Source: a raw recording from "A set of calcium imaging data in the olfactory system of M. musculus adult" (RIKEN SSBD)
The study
Two-photon GCaMP imaging in living adult mice of sensory neuron cell bodies, their axon terminals in olfactory bulb glomeruli, and mitral/tufted cells. The collection compares activity during nasal airflow (natural breathing, artificial sniffing or continuous flow) and during odors at several dilutions.

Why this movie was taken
It is one trial of a concentration series with amyl acetate and ethyl hexanoate; here ethyl hexanoate 1:100 (read from the file label). The mouse is tracheotomized, with artificial sniffing, one cycle per 0.6 s (inferred). GCaMP3 is in mitral/tufted cells, probably dendrites in glomeruli (inferred). Both panels show the same 509 x 24 µm strip, 0.66 µm per pixel, enlarged 3x. Top: fluorescence in gray, lightly smoothed. Bottom: dF/F against the 48-53 s mean, blurred 4 µm: black no change, red +30%, yellow +80%, white +150% or more, blue -25%, cyan -50%. 207 frames, 0.106 s apart, each the mean of 3 scans, cover 48.0 to 69.8 s of a 73 s recording. Odor onset near 55 s is inferred from other trials, unconfirmed here. No motion or bleaching correction; no stimulus or breathing trace.

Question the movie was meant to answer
Does fluorescence along the strip change around the presumed odor period, and if so where, when and in which direction?

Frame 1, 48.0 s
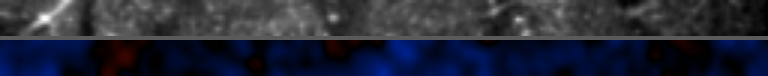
Mitral and tufted cells, the output neurons of the olfactory bulb, are being filmed at rest before the presumed odor. Each usually sends one apical dendrite into a single glomerulus, where its tuft receives glutamate from the axons of sensory neurons sharing one odorant receptor. Periglomerular and short-axon cells shape that input by inhibition, so an odor can excite some glomeruli while suppressing their neighbors. GCaMP3 reports calcium entering the dendrites, an indirect and slower trace of their electrical activity. The mottled neuropil patches are probably dendritic tufts in several glomeruli; the dark gaps between them may be glomerular borders or blood vessels, and the bright oblique process near one end is probably a labeled dendrite.

The pump draws air through the nose every 0.6 s, and airflow alone can drive some sensory neurons mechanically. Ethyl hexanoate, at a fairly strong 1:100, will test which tufts depart from this sniff-driven baseline.

For now calcium is near rest: most of the strip lies slightly below its 48–53 s mean, with only a few small patches weakly above it. This shallow, widespread dip could reflect sniff phase, spontaneous fluctuation, noise or slight tissue movement; one frame cannot separate them.

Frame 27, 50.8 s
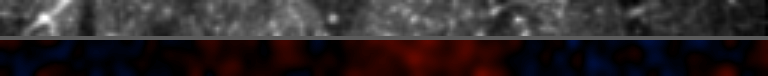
The mitral/tufted tufts are still in their baseline, and their calcium already follows the pump. GCaMP3 around the oblique dendrite peaks near 48.2, 48.8, 49.4, 50.0 and 50.6 s, every 0.6 s, swinging between about +3 to +9% and -6 to -11%. The neuropil across its gap, the large central patch and the far end show the same period with smaller swings. The central patch tends to crest about 0.1 s after the dendrite, and its baseline wanders as well, reaching +11% at 50.1 s and +7% at 50.8 s.

Inhaled air alone is therefore probably driving sensory axons, which release glutamate onto these tufts once per cycle; in other mice, mitral and tufted calcium locks to sniffing without added odor [PMC7378796]. The pump could also move the tissue, but any sideways movement at its rhythm is below 0.1 µm, and a lag between territories is not what a single shared movement would produce. A shift in depth cannot be excluded. These swings set the level that an odor response must exceed.

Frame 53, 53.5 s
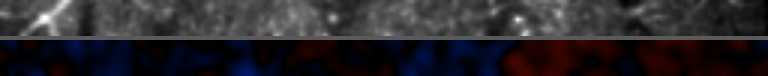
The mitral/tufted tufts are still in baseline, with no sustained odor-like rise, but one territory keeps its own timing. In the patch between the curved dark gap and the next gap, GCaMP3 stays about 10% up from 51.8 to 52.1 s while the large central patch and the oblique dendrite pass through a sniff trough and fall below their means. By 52.6 s the signs have reversed. At 53.1 s nearly the whole strip is raised, and by 53.5 s that patch is still mildly above its mean after the others have dropped.

The sharp switch in sign at the gap suggests a border between two glomeruli. Most of the strip cycles every 0.6 s, so the dips and the shared rise at 53.1 s are largely sniff phases; the patch beyond the gap is only weakly sniff-locked, and its rises of about half a second look more like spontaneous bursts.

The locked territories also peak in order. Over the baseline so far, the far-end tufts lead the central patch by about 0.14 s, the stretch before that patch by about 0.1 s and the dendrite by less. Airflow-driven input probably reaches each glomerulus with its own delay, set by input strength and local inhibition. All swings average below about 15%.

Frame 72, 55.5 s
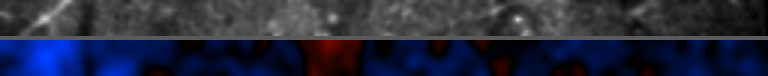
Around the presumed odor onset the tufts show no clear excitation, but the territory of the oblique dendrite drops out of the sniff rhythm to its lowest level so far. At 53.8 s only the patch just across the gap from that dendrite is raised, and it fades by 54.1 s. GCaMP3 then falls across much of the strip at 54.6 s, rises at 54.9 s and falls again at 55.2 s, which is one 0.6 s sniff cycle. The next crest, due near 55.4-55.5 s, does not come: the dendrite's territory averages about -17% and the neuropil across the gap about -9%, while a narrow zone around the small bright spot beside the central patch rises to about +6%.

The missing crest suggests that airflow-driven input to these tufts has just been reduced, probably through odor-evoked inhibition by periglomerular or short-axon cells, or through weaker release from their sensory axons. The same territory dips from about 55 s in three amyl acetate trials and a weaker ethyl hexanoate trial of this series, when acetate strongly excites other glomeruli, so chance drift is a poor explanation. Without a stimulus trace the odor link remains an inference, and a repeatable shift in depth is not excluded.

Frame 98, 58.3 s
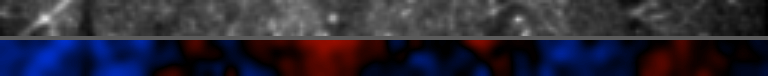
The mitral/tufted network now holds a pattern of opposite signs, and suppression spreads to a third territory. GCaMP3 around the oblique dendrite stays at about -16 to -19% from 55.5 to 56.6 s with almost no sniff rhythm; from 56.8 s small 0.6 s crests return, on a level still about 10% below the mean. The neuropil across the neighboring gap stays at about -7 to -13%. Beyond the curved gap, the territory slips from about +5% at 56.0 s to -7 or -8% by 57.5 s and remains low. The zone around the small bright spot climbs to about +10-12% and hardly follows the sniffs. From 56.7 s a small patch among the processes near the far end also rises.

Nearly three seconds spans several presumed sniffs, so this persistence, together with the loss and partial return of the rhythm, favors reduced airflow-driven firing over a chance dip. If the odor is on, local interneurons may be holding these tufts down while others gain weak input. The separate, later fall beyond the curved gap argues against one shared movement. Slow drift in depth could still contribute to the dendrite's dimming. No strong excitation is seen.

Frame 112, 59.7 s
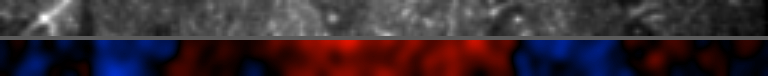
The mitral/tufted tufts are being recruited more widely: the weak excitation around the small bright spot now extends through the neuropil up to the curved dark gap. That neuropil flickers around its mean until 58.8 s, turns positive at 59.0 s and reaches about +12% by 59.7 s, while the bright-spot zone is near +15%. Beyond the gap, the territory that rose alone at 52.1 s stays about 5-8% below its mean throughout, supporting a functional border there, probably between glomeruli.

The rise outlasts a 0.6 s sniff and builds slowly, so calcium may be summing across sniffs as excitation gradually overcomes inhibition. In a weaker ethyl hexanoate trial of this series the same patch rises earlier and higher, which would fit more inhibition at the stronger dose, although these are single trials. Interneurons driven by the active tufts could be holding their neighbors down.

The oblique dendrite's dip eases to about -4% near 59.7 s, but that is a sniff crest: it returned to about -12% between crests, and the neuropil across its gap stays low. Opposite signs at a sharp border argue against uniform dimming, but uneven drift in depth remains possible.

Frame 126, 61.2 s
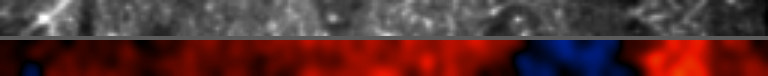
Mitral/tufted tufts in one territory at the far end have just been strongly excited. Calcium there stays only a few percent above its mean through 61.0 s, reaches +9% at 61.1 s and averages about +27% by 61.2 s, the strongest rise so far. Fine processes brighten together in place, within a territory sharply bounded on one side by the dark gap, which favors a true calcium influx over a focus shift. A synchronous burst of sensory-axon glutamate on one inhalation would produce such a step, probably in a single glomerulus; these tufts also led the sniff cycle at rest.

At the same moment the central patch rises to about +19%, and the oblique dendrite and its neighboring neuropil, low through most of 60.0-61.0 s, turn weakly positive. The patch between the curved gap and the next stays suppressed, perhaps by interneurons.

In the amyl acetate trials of this series, strong excitation starts at 55.0 s and collapses soon after 61 s. If this trial shares that timing, the burst comes as the odor is being removed, not as it arrives. Tufts could be released from inhibition, or respond to the falling concentration, as some mitral and tufted cells do [PMC6397952].

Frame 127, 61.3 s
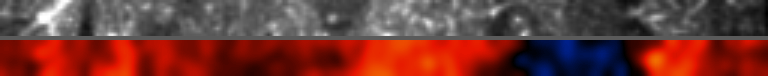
Excitation now reaches mitral/tufted tufts in several territories, so the far-end jump was the leading part of a wider response. Within about 0.1 s, GCaMP3 climbs to an average of about +22-25% in the oblique dendrite's territory and the neuropil across its gap, and about +32% in the central patch, while the far-end territory holds near +31%. The stretch between the first two and the central patch reaches only about +15%, so the recruitment is patchy.

Sensory axons of several receptor types are probably releasing glutamate on the same inhalation, with slightly different delays. A far end that leads and a central patch that follows by about 0.1 s repeat the order of the resting sniffs, so the lag probably belongs to these glomeruli. The dendrite's calcium could come from synaptic input plus spikes spreading into it. Because this territory was held below baseline just before, release from inhibition probably helps.

The territory beyond the curved gap stays about 6% below its mean, arguing against a global brightness change. Lateral inhibition from the excited neighbors is possible, but its dip preceded this rise and need not be caused by it.

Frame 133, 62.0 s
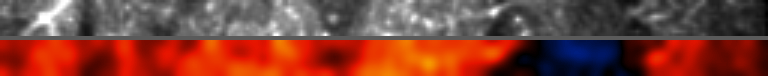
The mitral/tufted tufts renew their excitation on a second sniff, now recruiting a territory that lagged. GCaMP3 peaks at about 61.5 s in the oblique dendrite's territory (about +34%), the neuropil across its gap and the central patch (both about +39%), sags to about +15% in the dendrite and +28% in the patch at 61.8 s, then climbs again by 62.0 s. This spacing matches the 0.6 s pump cycle, with fresh glutamate from sensory axons on each inhalation adding to calcium not yet cleared. The sag is quick but comparable to how these tufts lose calcium after the last strong sniff in the acetate trials, where the signal halves in about 0.3-0.5 s.

The stretch before the central patch, only weakly raised on the first rise, reaches about +35% at 62.0 s as its neuropil brightens in place. Its glomerulus probably receives weaker or slower input that needed a second sniff to summate, or leaves inhibition later. The territory beyond the curved gap stays a few percent below its mean, consistent with continuing lateral inhibition.

A response renewed on a second sniff is not a single valve artifact, but its timing still fits odor withdrawal better than arrival.

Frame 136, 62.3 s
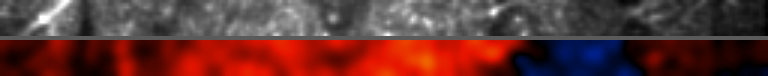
The mitral/tufted tufts are relaxing from the second peak in the order in which they were driven. The far-end territory declines first, already at about +17% at 62.1 s while the oblique dendrite and central patch are still near their peaks, and is at about +7% by 62.3 s. The dendrite's territory falls from about +28% to +9%, the stretch before the central patch from about +39% to +24%, and the central patch from about +44% to +31%.

Glutamate release probably wanes between inhalations, so each glomerulus loses calcium in its own sniff phase, and the far end, which leads, empties first. The losses are similar in size across the dendrite, stretch and patch; the central territories stay high because they began higher, so stronger or longer input there is likely but not shown by the fall itself. The dendrite's drop within about 0.2 s is at the fast end of what these tufts show in other trials, so a small shift in depth could add to it.

The territory beyond the curved gap remains suppressed as its neighbors weaken, so its inhibition, if that is what it is, does not simply follow their moment-to-moment activity.

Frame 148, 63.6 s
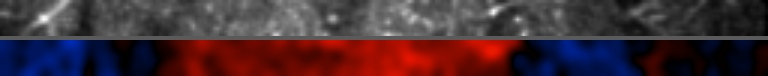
The mitral/tufted response is narrowing to the central territories, while the oblique dendrite's territory loses its excitation and falls below baseline. The central patch and the stretch before it swell again to about +35% at 62.7 s, about 0.6 s after the second peak, as a third inhalation would produce. GCaMP3 sinks to about +21-23% at 62.9 s, recovers to about +33% in the patch and +27% in the stretch by 63.1-63.4 s, and eases to about +20% and +13% by 63.6 s.

The dendrite reaches only about +13% at 62.7 s and +4% at the next crest, then falls to about -9% at 63.6 s. Its sensory input may be fading, or interneurons driven by the active tufts may now outweigh it. Because it was also low before 61 s, this may simply resume that earlier state. The dip at 62.9 s is shared by nearly the whole strip because all these territories follow the same pump cycle. No sideways movement accompanies it, although a small shift in depth could add to the rhythm.

The far-end tufts still rise by about 10-15% each sniff, ahead of the center, and the territory beyond the curved gap stays suppressed.

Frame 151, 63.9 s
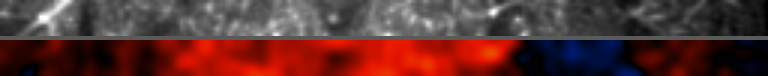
The mitral/tufted tufts are being driven again, about 0.5-0.6 s after the previous partial recovery, which fits a further inhalation delivering glutamate onto tufts whose calcium had not cleared. GCaMP3 in the stretch before the central patch rises to about +24% at 63.8 s, and in the patch to about +28% at 63.9 s, highest beside the curved gap. Starting each cycle from a raised level probably keeps these territories above the rest.

The oblique dendrite's territory swings from about -9% to only +6%, well below its first peaks. The fall at 63.6 s was therefore at least partly a trough between sniffs, although its drive does seem weaker, perhaps through fading input or local inhibition. The far-end tufts reach about +10% already by 63.7 s, earlier than the center, as on resting sniffs.

The territory beyond the curved gap stays suppressed and eases only slightly. The nearly strip-wide rise is staggered from far end to central patch, as sniff-timed synaptic input with different delays would be; one shared movement would not stagger it, though some shift in depth may add.

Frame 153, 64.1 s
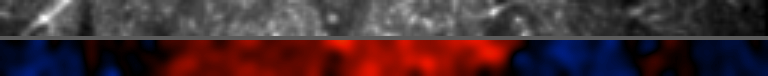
The mitral/tufted tufts are relaxing after the latest drive, and the two central territories separate because they run in different sniff phases. GCaMP3 in the stretch before the central patch falls from about +23% at 63.9 s to +17% and then +13% by 64.1 s, while the central patch holds at about +27% at 64.0 s and only then eases to about +21%. The stretch crests about 0.1 s before the patch at rest too, so much of this gap reflects a later input phase in the patch, not calcium held longer. The patch's higher crest does suggest stronger glutamate input or less local inhibition.

The oblique dendrite's territory passes through its mean at 64.0 s and is mildly suppressed by 64.1 s, showing little carry-over. The territory beyond the curved gap stays at about -5 to -6%, and much of the far end turns slightly negative. Waning airflow-driven input probably lowers all of these together; a shift in depth could add to it, but would not explain the staggered order.

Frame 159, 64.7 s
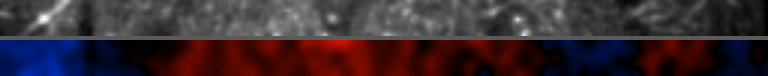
The mitral/tufted tufts go through another sniff-like cycle, but the response is weaker and the two central territories converge. GCaMP3 in the central patch drops to about +16% at 64.2 s and barely recovers, to +17%. The stretch before it climbs to about +20% at 64.4 s, about 0.6 s after the last peak, before the two sink to about +10% and +8% by 64.7 s. Successive crests in the central patch have fallen from about +44% at 62.1 s through +36%, +33% and +28% to +17%. That steady decay is what odor clearing from the nose, or adapting sensory axons, would produce.

The far-end tufts rise first, reaching about +13% by 64.3 s, as they do on most sniffs, so their input probably arrives earlier in each inhalation. The oblique dendrite's territory only reaches its mean before falling to about -12%.

The suppressed territory beyond the curved gap nears its mean at 64.4-64.5 s and dips only mildly afterward. Lateral inhibition could be easing as its neighbors weaken, though part of this shared rise and fall is the sniff cycle itself.

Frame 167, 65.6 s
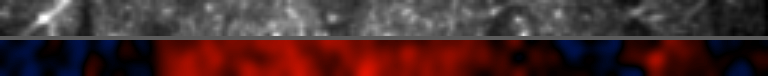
The mitral/tufted tufts go through two more sniff-like cycles at a low level, without regaining their earlier strength. After the 64.7 s trough, GCaMP3 in the central territories reaches only about +10-14% near 64.9-65.0 s, sags to about +6-7% at 65.3-65.4 s, then rises to about +15-17% by 65.6 s. The 0.6 s between crests fits the pump, so sensory axons are probably still releasing glutamate on each inhalation. The decline has slowed and varies from sniff to sniff, so some drive above baseline remains.

The far-end tufts again lead slightly, reaching about +12% by 64.9 s and rising from 65.5 s. At 65.6 s the raised stretch ends abruptly against the neuropil next to the oblique dendrite's gap, probably at a glomerular border. That neuropil and the dendrite only reach about their means at each crest. The dendrite's side branch brightens with them without becoming thinner, so its appearance gives no sign of a lateral shift or a loss of sharpness, although a change in depth cannot be ruled out. The territory beyond the curved gap stays a few percent below its mean and touches it at 65.6 s.

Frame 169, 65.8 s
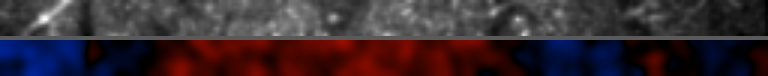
The mitral/tufted tufts relax after the 65.6 s peak, and only the central territories remain clearly above baseline. GCaMP3 in the stretch before the central patch eases from about +17% to +10%, and in the patch from about +15% to +10%, by 65.8 s, so lingering calcium or continuing glutamate release probably bridges the gap until the next inhalation.

The oblique dendrite's territory is at about -4% at 65.7 s, then falls to about -10% by 65.8 s, while the neuropil just across its gap stays near its mean. Because the reference mean includes airflow-driven activity, a real dip would mean less drive than before the odor, perhaps through interneuron inhibition or weaker sensory input. The drop is no larger than this territory's resting sniff swings, and the side branch dims without widening, so nothing requires a focus shift, though one could contribute.

The far-end tufts weaken from 65.7 s, and the territory beyond the curved gap sinks again to about -5%, so its easing at 65.6 s was brief.

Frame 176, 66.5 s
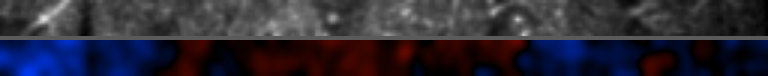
The mitral/tufted tufts go through one more sniff-like cycle and return almost to their resting level between sniffs. GCaMP3 in the central territories eases to about +4-6% by 65.9-66.0 s, climbs to about +12% at 66.2-66.3 s, then falls to about +3-4% by 66.5 s. This crest comes 0.6-0.7 s after the last, so inhalation-timed glutamate release probably continues. The stretch before the central patch crests slightly earlier than the patch, as it does at rest, and the far-end tufts rise at 66.0-66.1 s, earlier still.

The troughs have fallen gradually over the last cycles, so the sustained part of the response is fading through odor clearing or adaptation, while the sniff-timed part remains.

The oblique dendrite's territory swings from about -14% to -3% and back, a range like its resting swings but centered lower, so its baseline drive is probably still reduced. A shift in depth could add to this. The territory beyond the curved gap stays at about -5% even at the crest, which movement shared by the whole strip would not explain.

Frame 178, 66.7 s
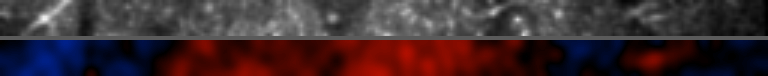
The mitral/tufted tufts of the central territories are being driven again from their low trough, so the response has not ended. GCaMP3 rises first around the small bright spot and the adjoining edge of the central patch at 66.6 s. By 66.7 s it has spread through the whole patch, from about +4% to +15%, and the stretch before it, from about +3% to +10%. The climb fits glutamate release on the next inhalation of the 0.6 s cycle, and a rise over 0.2 s is within GCaMP3's reach.

The far-end tufts gain only about 3% here, so their usual lead is not evident on this sniff; their input varies in strength from cycle to cycle.

The oblique dendrite's territory stays suppressed, easing from about -14% to -8%, and the neuropil across its gap moves toward its mean. The suppressed zone beyond the curved gap shrinks, its nearest part reaching the mean. A small shift in depth could add to this shared rise, but the larger central gain is probably synaptic.

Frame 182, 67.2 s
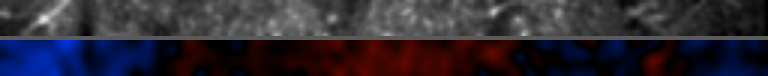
The mitral/tufted tufts complete another sniff-like cycle, and the central patch again crests higher and falls later than the stretch before it. GCaMP3 peaks near 66.9 s at about +19% in the patch and +13% in the stretch, about 0.6 s after the last peak, as glutamate released on the next inhalation would produce. By 67.0 s the stretch is at about +9% while the patch is still near +18%; by 67.2 s the patch is at about +7% and the stretch close to its mean. The difference resembles 64.1 s: the patch runs later in the sniff cycle and, on this sniff, probably receives stronger input.

The oblique dendrite's territory eases to about -5%, then sinks to about -14%, within the range of its recent sniff cycles. Its side branch dims but does not broaden, so there is no clear sign of defocus, and reduced drive remains the simpler reading.

The territory beyond the curved gap turns weakly positive, about +4%, at the crest before returning to around its mean, so its suppression is less fixed than it seemed at 66.5 s. Either its inhibition is loosening or a sniff-timed input reached it too.

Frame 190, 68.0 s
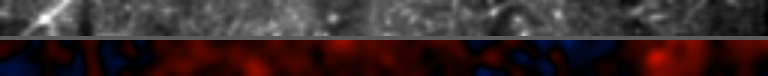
The mitral/tufted tufts go through one full sniff-like cycle and start another, and the far-end territory is now the most strongly excited. GCaMP3 there reaches about +10-13% at 67.3-67.4 s and about +14% at 67.9 s, roughly 0.6 s apart, with the brightest processes near +25%. Both rises come before the central patch's crest of about +12% at 67.5 s and the broader rise at 68.0 s. This agrees with the resting order, so the far-end glomerulus probably receives earlier input on each inhalation.

The central territories trade places: the patch outlasts the stretch before it at 67.6 s, but by 67.9-68.0 s the stretch reaches about +8% while the patch stays near +3-4%. The patch therefore has no stable advantage; adaptation or local inhibition may be weakening its drive, and both are now within the size of resting fluctuations.

The oblique dendrite's territory swings between about -11% and its mean, keeping its sniff rhythm on a lowered baseline; a depth shift could add, but is not needed. The territory beyond the curved gap is weakly raised, by about 5-7%, at 67.4-67.5 s, then returns to around its mean, so its suppression is not sustained.

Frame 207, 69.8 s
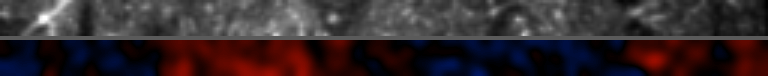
The mitral/tufted tufts keep their sniff rhythm, but the central territories no longer hold calcium between cycles, and the response is close to its resting pattern. GCaMP3 crests at about 68.7, 69.2 and 69.8 s. In between, the stretch before the central patch falls to its mean and the patch to about -3%, so the extra drive has mostly gone, through odor clearing, adaptation or local inhibition.

At 69.8 s the stretch rises to about +11%, more than on the two sniffs before, while the patch stays around its mean. Its glomerulus may still receive somewhat stronger inhalation-timed glutamate, although a single crest of this size exceeds its resting swings only slightly. The oblique dendrite's territory cycles between about -13% and its mean. Its side branch brightens and dims with the cycle without changing width, so the rhythm looks like that of the baseline, lowered by about 7%.

The far-end tufts still reach about +8-10% each cycle, ahead of the others, and the territory beyond the curved gap is mildly suppressed, at about -2 to -6%. The response that began near 61.2 s has faded to small residual differences between territories.

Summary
Mitral and tufted cells receive glutamate from sensory axons in glomeruli, while local interneurons inhibit them; GCaMP3 reports the resulting calcium. From 48 to 55 s their presumed dendritic tufts followed the pump every 0.6 s, each territory with its own delay. From about 55.2 s the oblique dendrite's territory lost this rhythm and fell to about -17%, and neuropil across its gap fell about 10%. A zone around the small bright spot rose to about +10-15%, the territory beyond the curved gap sank to about -7% by 57.5 s, and the central patch rose slowly from 59 s to about +12%.

At 61.2 s a stronger burst began at the far end and spread within about 0.2 s to the dendrite and central patch. The stretch before that patch followed at 62.0 s, with central crests of about +40-44% at 62.1 s. Later crests came every 0.6 s and shrank steadily. The dendrite soon fell below baseline, and the territory beyond the curved gap stayed mostly suppressed, probably through local inhibition. By 68-69.8 s only small differences remained.

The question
Yes: fluorescence changes at both ends of the presumed odor period, in both directions and by territory. Near 55 s the change is mainly suppression at the dendrite's end plus a weak rise around the bright spot; slow excitation of the central patch follows from 59 s. The strongest excitation comes from 61.2 s and fills the central territories, with briefer rises at the dendrite and far end.

In the amyl acetate trials of this series, excitation starts at 55.0 s and collapses soon after 61 s, and the weaker ethyl hexanoate trial shows the same burst near 61.3 s. The burst here therefore probably marks odor removal, not late arrival. Sideways movement is too small to explain these changes; movement in depth cannot be excluded, and without a stimulus trace the odor link remains inferred.

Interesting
First, the largest excitation comes when the odor probably ends. Falling concentration could relieve inhibition, or drive cells that respond to decreases, as described for some mitral and tufted cells [PMC6397952]. I am fairly confident of the timing because the weaker trial repeats it, less of the mechanism. Recording odor concentration, varying pulse length and imaging axon terminals would test it.

Second, territories peak in a fixed order on each sniff: the far end leads the central patch by about 0.14 s at rest and after 61 s, and the order repeats in four other trials. Glomeruli probably receive airflow-driven input with different delays. Confidence in the order is high; its cause is open. Blocking the nostril, or varying airflow with a recorded pump signal, would test it.

Third, neighboring territories hold opposite signs across the curved gap (59.7, 63.6 s). The territory beyond it is strongly excited by acetate, so it can respond; here it is held down, perhaps by lateral inhibition. I am confident of the border, less of the mechanism, because its suppression preceded the strong excitation. Blocking GABA receptors locally would test it.

